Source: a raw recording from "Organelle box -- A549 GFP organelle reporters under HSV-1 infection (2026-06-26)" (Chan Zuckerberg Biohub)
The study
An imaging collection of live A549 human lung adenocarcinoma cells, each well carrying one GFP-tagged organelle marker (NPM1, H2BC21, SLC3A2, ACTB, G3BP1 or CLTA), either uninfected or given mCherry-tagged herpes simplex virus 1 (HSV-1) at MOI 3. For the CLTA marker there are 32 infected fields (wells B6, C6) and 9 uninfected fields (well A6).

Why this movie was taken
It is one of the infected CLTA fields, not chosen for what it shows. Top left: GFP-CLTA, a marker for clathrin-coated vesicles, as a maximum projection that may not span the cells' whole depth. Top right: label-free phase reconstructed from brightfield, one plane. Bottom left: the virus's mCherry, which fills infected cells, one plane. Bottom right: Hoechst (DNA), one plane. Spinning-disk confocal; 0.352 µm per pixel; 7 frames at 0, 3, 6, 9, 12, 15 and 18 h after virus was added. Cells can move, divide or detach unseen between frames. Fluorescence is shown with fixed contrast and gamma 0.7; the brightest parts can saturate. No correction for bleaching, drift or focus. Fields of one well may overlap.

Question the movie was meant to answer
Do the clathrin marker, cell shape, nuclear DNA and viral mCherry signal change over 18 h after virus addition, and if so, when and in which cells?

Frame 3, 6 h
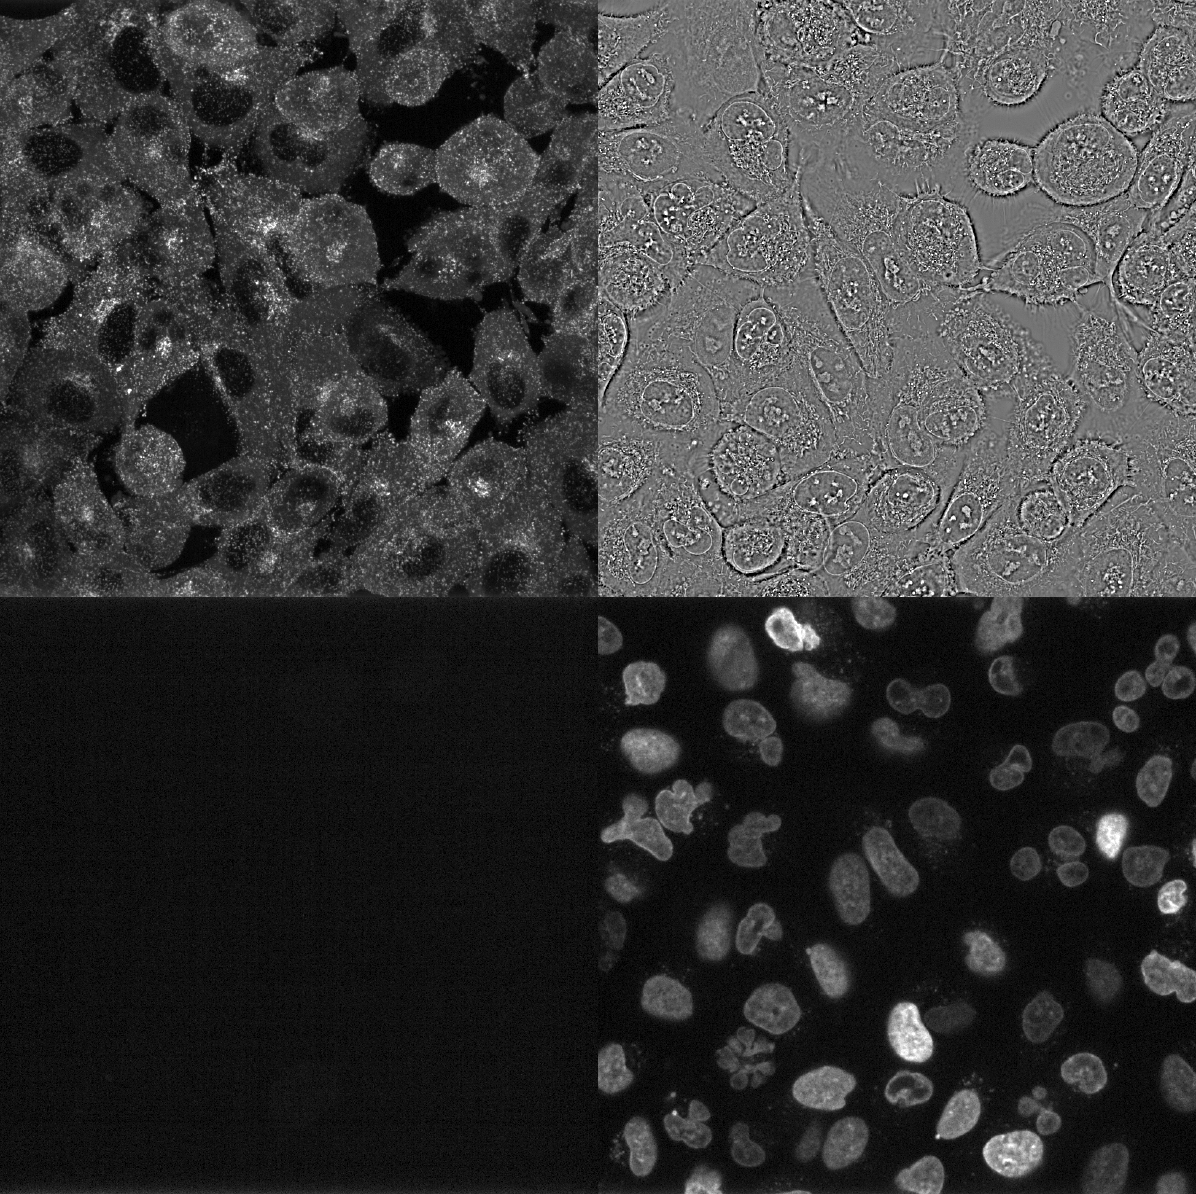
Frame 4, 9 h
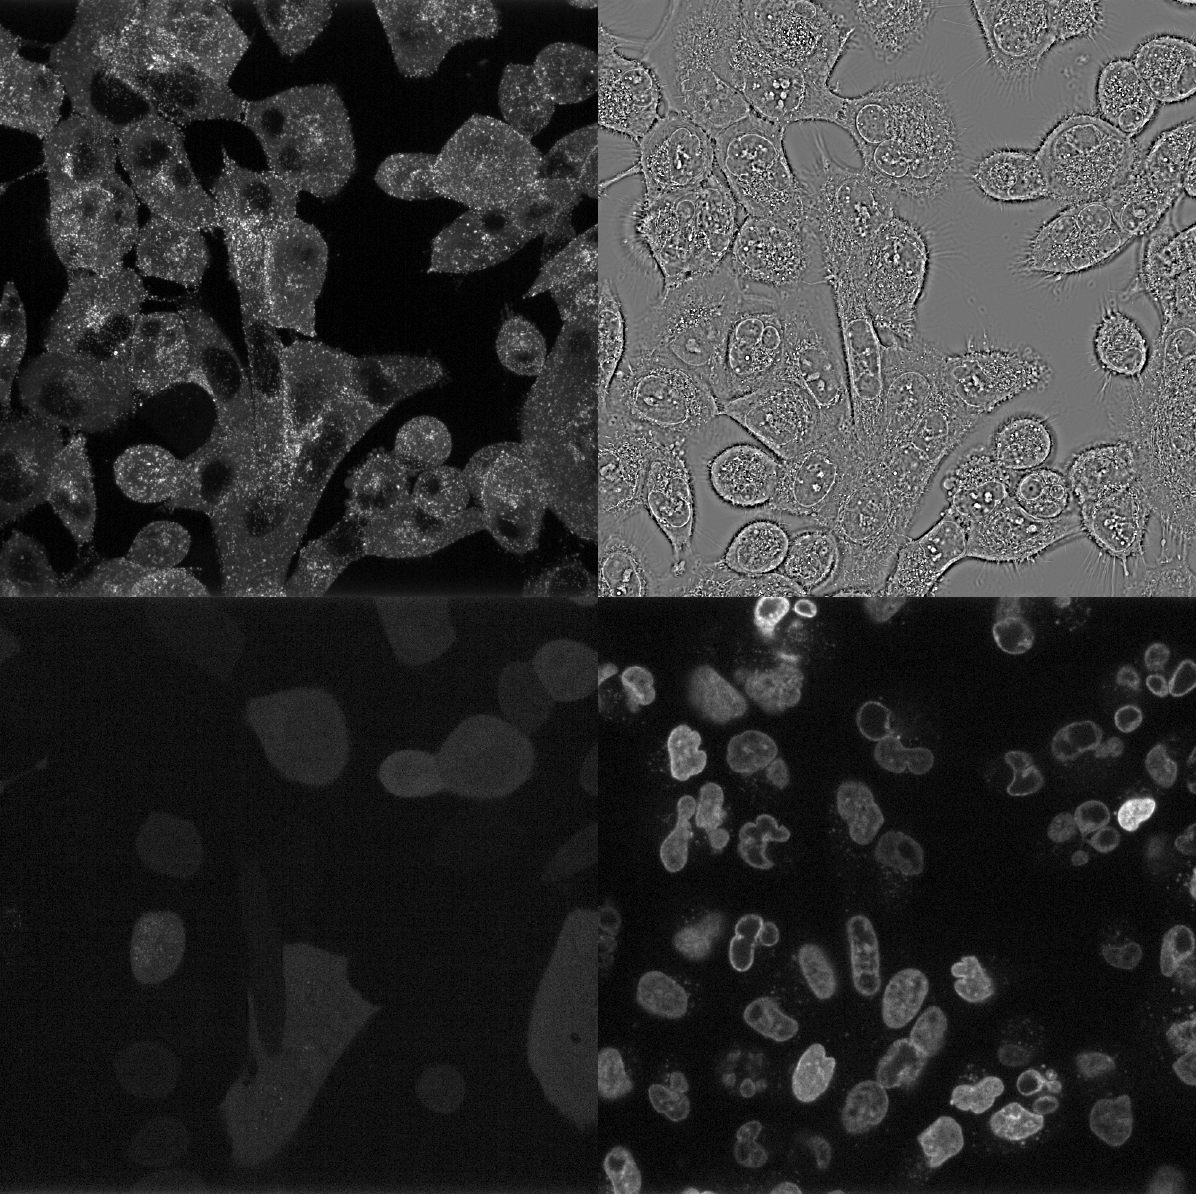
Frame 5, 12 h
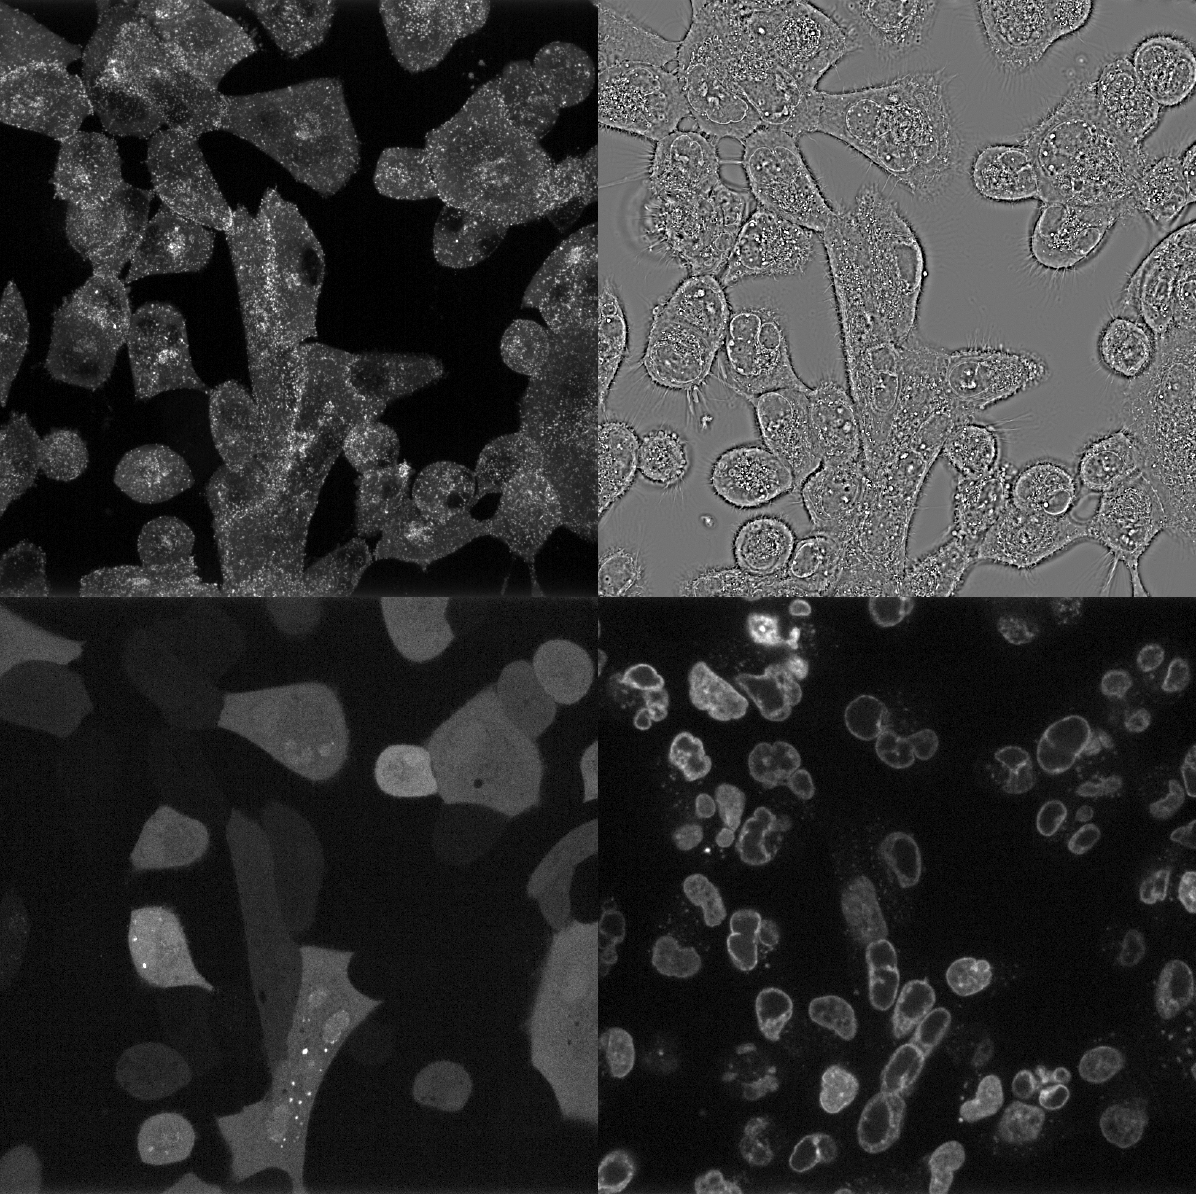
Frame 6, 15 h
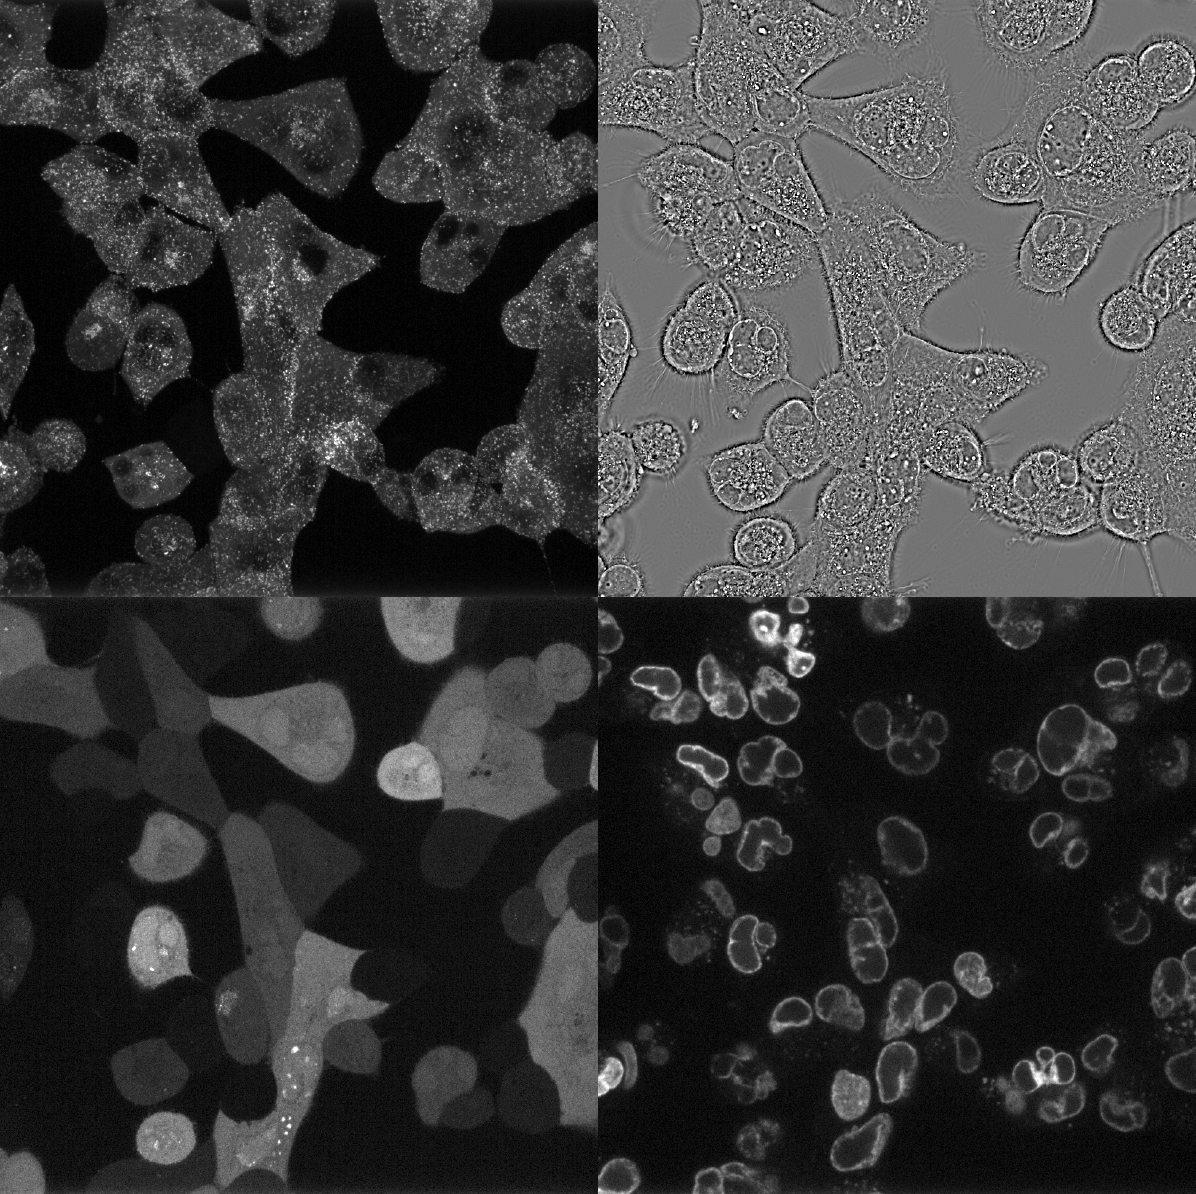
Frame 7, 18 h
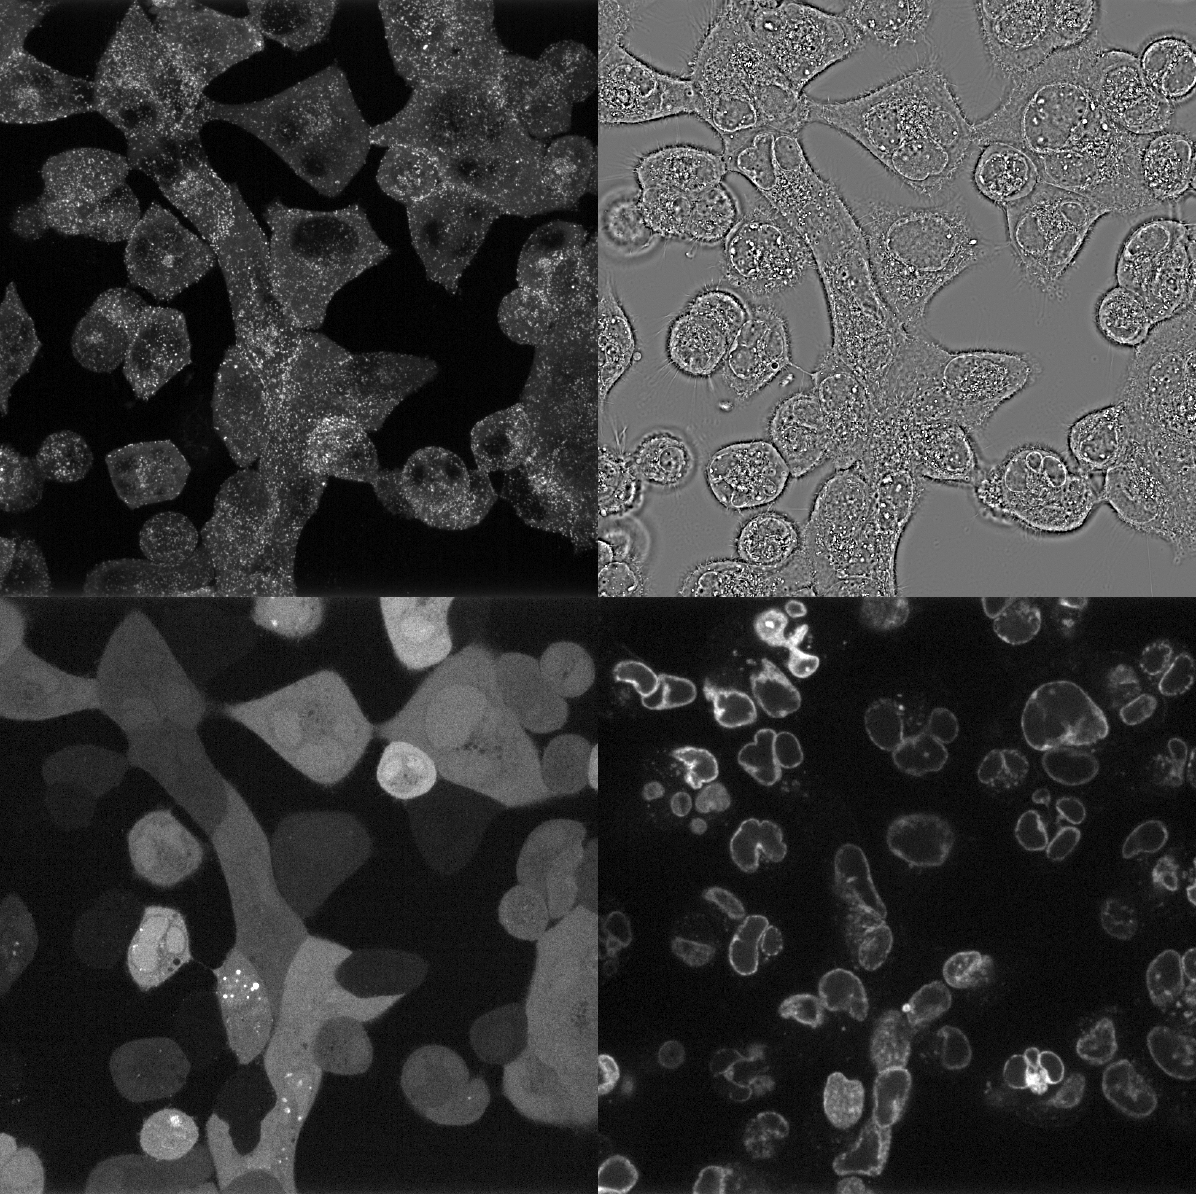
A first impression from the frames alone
Nuclei in one shared cytoplasm reach chromatin margination together within about 3 h. Seen: at 9 h the mCherry-positive area encloses about four nuclei, and only one is clearly dark-centred. By 12 h the whole row has dark interiors and Hoechst rims, while unfused cells remain mixed. Known: HSV-1 replication compartments push chromatin outward. Inference: fusion may let viral proteins or capsids from an advanced nucleus speed up its neighbours, so the cytoplasm would set the pace. Alternative: the cells were independently infected and were all close to margination anyway. This is one syncytium sampled every 3 h.

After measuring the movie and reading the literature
Fused herpes-infected cells often hold nuclei at mixed stages
In one fused herpes-infected cell, three lagging nuclei joined a leading one in pushing their DNA to the rim between 9 and 12 h, but 9 of 11 multinucleate infected cell areas held nuclei at mixed stages at 9 h, and whether sharing a cytoplasm speeds up the laggards could not be settled.

First, the limits. The test the claim needs, faster imaging with a membrane label and a marker for viral replication, cannot be run here. The nearest available test, conversion of infection-matched nuclei, was inconclusive: 7 of 15 nuclei sharing cytoplasm with a marginated nucleus converted in the next 3 h, against 4 of 23 alone in their mCherry area (p = 0.07; 4 of 12 without the main syncytium). That leans towards the first reader's idea.

HSV-1 replication compartments push host chromatin to the nuclear rim. The observation is real. At 9 h four nuclei lie in one cell whose mCherry is flat between them and steps down at its borders. Their Hoechst centre/rim ratios are 0.90, 1.01, 0.57 and 0.96; at 12 h all are 0.34-0.47, whatever the rim width or gamma treatment. Hoechst and mCherry are single planes, not projections, so a plane change could alter a nucleus, but uninfected nuclei nearly never fall below 0.6. Sampling every 3 h makes events look simultaneous.

It was not one joint event. At 6 h a nucleus at that spot was already marginated (0.44) in a faintly mCherry-positive cell: one leader, three followers, over about 6-12 h. The simplest reading, inferred, is that an advanced cell fused with neighbours whose nuclei were less advanced.

Mixed stages recur. At 9 h, 9 of 11 multinucleate mCherry areas in four infected fields, including 3 of 3 in this one, held both kinds of nucleus. Chance would also give many. Nuclear pairs sharing cytoplasm differed more than mCherry-matched pairs in separate cells at 9 h (0.35 against 0.19), but not at 12, 15 or 18 h. At matched mCherry, fewer nuclei in shared cytoplasm were marginated at 9 h (12/29 against 17/23, p = 0.026), but this weakened in a narrower mCherry range (p = 0.19) and vanished later. A stronger hand-picked version (13/13 against 5/15) is not relied on.

Against a shared pace, a laggard in B_6_3 stays behind at 12 and 15 h beside marginated nuclei, and two in C_6_8 are only intermediate at 12 h. Switching within one frame is also common elsewhere. For it, three of three followers here switched, against 2-3 of 12 poorly matched neighbours.

The record reports none of this. Gradual margination (PMC6832731), cell-to-cell spread in onset (PMC5671993) and fusion drawing in neighbours (PMC5962101, PMC7717522) are known. I found no nucleus-by-nucleus staging in HSV-1 syncytia; the search was limited.

Verdict: observation confirmed; pace-setting by cytoplasm cannot be decided.

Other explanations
1. Shared cytoplasm accelerates recipient nuclei (first reader's inference). For: 3/3 vs 2-3/12 in this field; infection-matched 7/15 vs 4/23 (p = 0.07), weaker without the main syncytium (4/12). Against: not significant; in B_6_3 a laggard scores 0.94, 0.74, 1.02 at 9, 12, 15 h beside two marginated nuclei (the last blurred or overlapped), and in C_6_8 laggards at 1.10 and 0.82 reach about 0.65 at 12 h. About 22%.
2. Nuclei independently infected (MOI 3) and all near margination anyway, fusion incidental. For: field-wide rise from 0.17 to 0.43 in the same interval. Against: most unfused non-marginated neighbours did not switch. It overlaps with the preferred view. About 13% as a complete explanation.
3. Focus or single-plane artefact. Against: uninfected nuclei nearly never score below 0.6 (2 of 43 at worst) and edges are sharp at 9 and 12 h. About 2%.
4. Cells that merely abut. Against: flat mCherry inside, step at neighbours. About 3% for the main syncytium; higher for automatically grouped areas.

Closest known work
Nearest: PMC6832731 (opened, passages): live HSV-1-infected Vero and B cells; chromatin margination is gradual and concurrent with replication-compartment growth. Same nuclear change; no comparison inside syncytia in the passages read.
PMC5671993 (opened, passages): HSV-1 mCherry onset varies by more than 3 h between cells at MOI 5. Same asynchrony, single cells.
PMC5962101 (opened, passages): HSV-1 fusion by Syn mutants or salubrinal; mutant gB prefers fusing with adjacent uninfected cells. Recruitment, no staging of nuclei.
PMC7717522 (opened, passages): VZV syncytia add newly contacted cells at the edge. Same recruitment, other virus, no chromatin timing.
PMC4431828 (opened, passages): VZV fusion passes viral proteins in bulk by diffusion. Same protein sharing, neurons, no margination.
PMC13556964 (opened, passages): review of syncytial HSV-1; no nuclear synchrony measurement found.
Left as new: only nucleus-by-nucleus margination stages within a few HSV-1 multinucleate areas.

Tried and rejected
- Hand-picked 13/13 vs 5/15 at 9 h: post hoc and pseudo-replicated, with debris, micronucleated and binucleate items dropped; not relied on after the automatic version gave 17/23 vs 12/29 or 10/15 vs 8/19.
- Fisher 3/3 vs 2/12 as proof: one syncytium, controls not infection-matched.
- Speed of conversion as evidence of acceleration: same drop occurs in many other nuclei.
- Late discordance in the main field (1.19 at (290,445), 1.05 at (270,334), 18 h): nuclei overlap or are out of plane.
- Mixed-stage areas fall from 9/11 at 9 h to 15/23 at 12 h and 8/18 at 15 h; random pairing of single nuclei would also give many mixed areas, so 9/11 alone is weak.
- Automatic grouping errs with lobed nuclei and abutting cells; examples were checked by eye.
- B_6_1's large faint cell had three unmarginated nuclei and no leader at 9 h; not all could be tracked.
- Not possible here: faster frames, membrane label, viral genome or ICP4/ICP8 label; 28 of 32 infected fields not opened.

